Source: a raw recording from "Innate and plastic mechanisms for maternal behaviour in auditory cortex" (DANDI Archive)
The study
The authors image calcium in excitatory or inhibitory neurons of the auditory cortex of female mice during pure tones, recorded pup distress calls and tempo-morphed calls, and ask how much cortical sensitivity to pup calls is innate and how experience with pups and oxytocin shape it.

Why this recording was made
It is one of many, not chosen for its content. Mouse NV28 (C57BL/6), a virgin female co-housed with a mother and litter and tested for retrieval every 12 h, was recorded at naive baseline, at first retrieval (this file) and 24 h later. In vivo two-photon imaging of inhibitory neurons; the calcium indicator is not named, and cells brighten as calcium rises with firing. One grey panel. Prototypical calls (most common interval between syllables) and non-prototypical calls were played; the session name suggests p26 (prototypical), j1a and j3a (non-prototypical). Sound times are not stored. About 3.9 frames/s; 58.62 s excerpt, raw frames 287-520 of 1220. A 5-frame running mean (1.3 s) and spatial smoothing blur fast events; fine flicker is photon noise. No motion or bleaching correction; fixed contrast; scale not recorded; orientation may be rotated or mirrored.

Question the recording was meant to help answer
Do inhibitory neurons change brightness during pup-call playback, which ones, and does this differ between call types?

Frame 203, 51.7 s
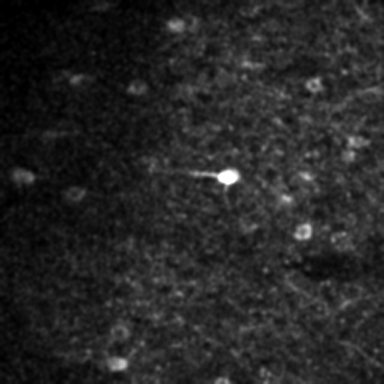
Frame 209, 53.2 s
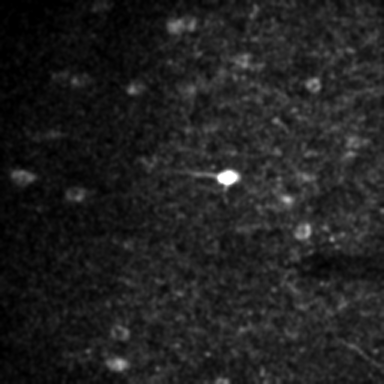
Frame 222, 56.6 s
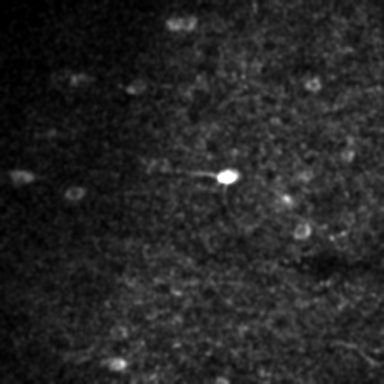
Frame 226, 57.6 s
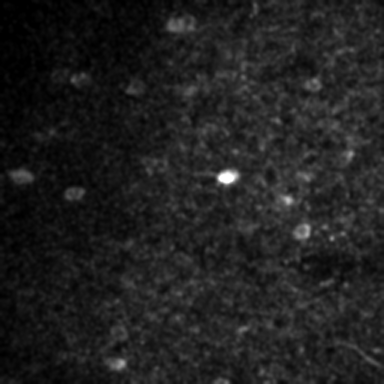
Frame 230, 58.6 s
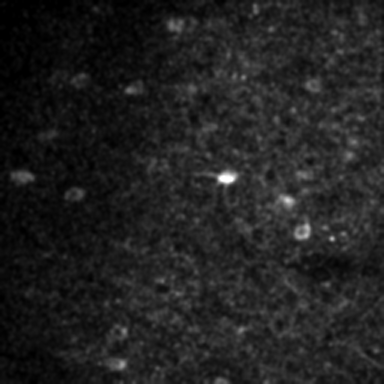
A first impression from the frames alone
A nearly invisible cell switches on beside the topmost neuron for about six seconds, and other persistent changes accompany it. Seen: through about 50 s the topmost neuron looks essentially single. From about 51 s a second body of similar size appears against it, peaks near 52.7 s and remains visible to about 57.6 s, far longer than any mesh event. The topmost cell rose by itself at 47.4 s, so the touching pair behaves independently. Over the same period the central soma is mostly clipped, a faint horizontal streak shows in the dim flank and a small profile appears in the upper mesh by 53.2 to 53.5 s. Inference: a normally silent interneuron enters a sustained firing bout while the network changes state. The rival reading, which the notes underweight, is that the slide at 50.3 s left the tissue at a slightly different depth for several seconds. New profiles at several sites favour that rival, while the fading of the new soma near 58 s and the unchanged ring-shaped cells argue partly against it.

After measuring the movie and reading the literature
A faint neuron lights up for five seconds
In the hearing cortex of one mouse hearing pup calls, one inhibitory neuron that was barely visible beside a brighter one lit up once for about five seconds and faded, most likely an ordinary burst of activity, although the tissue also moved slightly as it began.

A depth stack, sound times and behaviour are not available, so depth could be tested only through mesh texture, and call responses not at all. Everything below concerns one event in one cell.

Auditory cortex inhibitory neurons were imaged in a co-housed virgin female while pup calls played. The first reader saw a second cell appear beside the topmost neuron late in the clip. The cell is real. A ring-shaped soma brightens about threefold above local background, stays above half-maximum for about 5.4 s (frames 205-225) and fades. Temporal averaging blurs it by up to 1.3 s but cannot create it. Its touching neighbour stays level. It is not quite silent: a faint ring is present earlier, with a small bump near frame 132.

The claimed accompaniment is weaker: 1 of 3 changes holds. The central cell stays high, as it also did near frame 125; the small profile near the dots is brief and had appeared before; the flank streak does not clearly rise.

Was it calcium, or tissue moving in depth? In this mouse's baseline movie the cell at the same position is the brighter of the pair and fluctuates continuously, so it is an established neuron. Mesh texture moves toward that baseline plane at onset, further than at any earlier time, and 4 of 7 other cells brighter in that plane rise then. The first reader's depth worry was well founded. But the shift falls by more than half by frame 212 while the cell stays bright, and earlier frames with equal shift never exceed 425 units. A model trained on earlier texture and position predicts about 305-319 units against 534-571 observed, and none of 4 cells that should dim in that plane did. Against this, the model also under-predicts one other cell, the three humps follow vertical motion (r=0.81), the nearby proxy falls as the cell fades, and the cell's pattern resembles the baseline plane.

I put an ordinary calcium event at about 80% and depth alone at about 13%. An arousal or movement episode could drive both; that is untested.

Such events are not rare in this dataset: about 9 of 15 sites flagged by the same filter look like cell bodies, in 3 of 5 other movies. The nearest paper I opened, PMC10216262, already reports heterogeneous state-linked single-cell activity in auditory cortex; PMC7318612 describes the depth confound. What is left is one further example. The source paper was not readable; its abstract concerns population tuning. The apparent exchange of dominance between the two neighbours across sessions is confounded by depth and sound, and is not credited.

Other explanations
Depth shift alone reveals a steadily bright cell: about 13%. For: the onset coincides with the largest texture change of the clip, toward a plane in which this cell is bright (1204 units versus 298); 4 of 7 other cells brighter in that plane rose at onset; the fade coincides with a fall in the nearby proxy. Against: the texture model predicts about 305-319 and observed values are 534-571; matched-proxy earlier frames never exceed 425; 0 of 4 cells that should dim did so. The model is linear and trained on smaller movements, so a sharp or off-axis shift at the top edge is not excluded.
A general arousal or movement state drives motion, the central cell and this cell together: a possible cause of the event, perhaps 35%, as a sub-case of the best explanation. The smaller bump near frame 132 also follows a texture excursion and a central-cell peak. That is 2 occasions, with no behaviour trace.
Call-evoked response: possible, not testable.
Lateral slide: under 2%; shifts are under about 1 px and similar positions earlier show no ring.
Bleed-through from the topmost cell: under 1%; its own rise near frame 188 did not raise the new site.
Noise, clipping or repeated frames: under 1%.
Processing of the excerpt: the 5-frame mean and 1.1 px smoothing can lengthen a transient by up to about 1.3 s and soften its edges, but cannot make a 21-frame event; contrast is fixed. Excerpting hides whether the cell brightens elsewhere in the 1220 frames, so 'rare' holds for this clip only.

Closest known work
Nearest: PMC10216262 (opened, passages): two-photon calcium imaging in mouse auditory cortex; individual SOM and non-SOM cells are positively or negatively modulated at arousal transitions. Same: area, method, heterogeneous single-cell activity. Differs: cell class identified, pupil and running measured, motion corrected. Left as new: only one more example, in one unclassified interneuron of a co-housed virgin.
PMC7318612 (opened, passages): axial shifts of several microns in behaving mice cause intensity fluctuations in VIP synapse imaging. Same: the confound here. Differs: synapses, with a reference volume.
PMC3952511 (opened, passages): induced barrage firing in neurogliaform cells, about 36 s in vivo after about 850 spikes. Same: sustained interneuron firing. Differs: electrically induced, far longer, anaesthetised; nothing here points to it.
PMC8387235 (opened, passages): co-housed virgins' auditory cortex responses rise up to retrieval onset, by tetrodes and photometry. Same: behaviour. Differs: no single-interneuron imaging in the passages read.
PMC5030095 (not opened, abstract seen): locomotion increases interneuron calcium activity in visual cortex. Differs: area, and locomotion measured.

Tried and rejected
1. A five-landmark affine fit to the baseline movie put the cells about 10 px off, so its traces are discarded. Twelve-patch template matching gave a consistent offset of about (-31,+6) px, r 0.58-0.91.
2. Regional registration first failed on a library argument, then was rerun.
3. Texture correlation to the earlier mean fell slightly in the bout (0.87-0.90) and correlation to the baseline plane rose (0.60-0.62 versus 0.56-0.61). That favoured the depth rival and led to the proxy and texture-model tests.
4. Spatial-pattern comparison of the new cell is mixed.
5. The texture model also under-predicts cell c348 at (348,153) in frames 212-225 (486-515 versus 617 observed), so its residual is not unique to the new cell, and the whole-field model over-predicts the touching cell (770 versus 697).
6. rec_15980822 shows a different field, so it cannot test this cell.
7. Only the smoothed 8-bit excerpt was available.

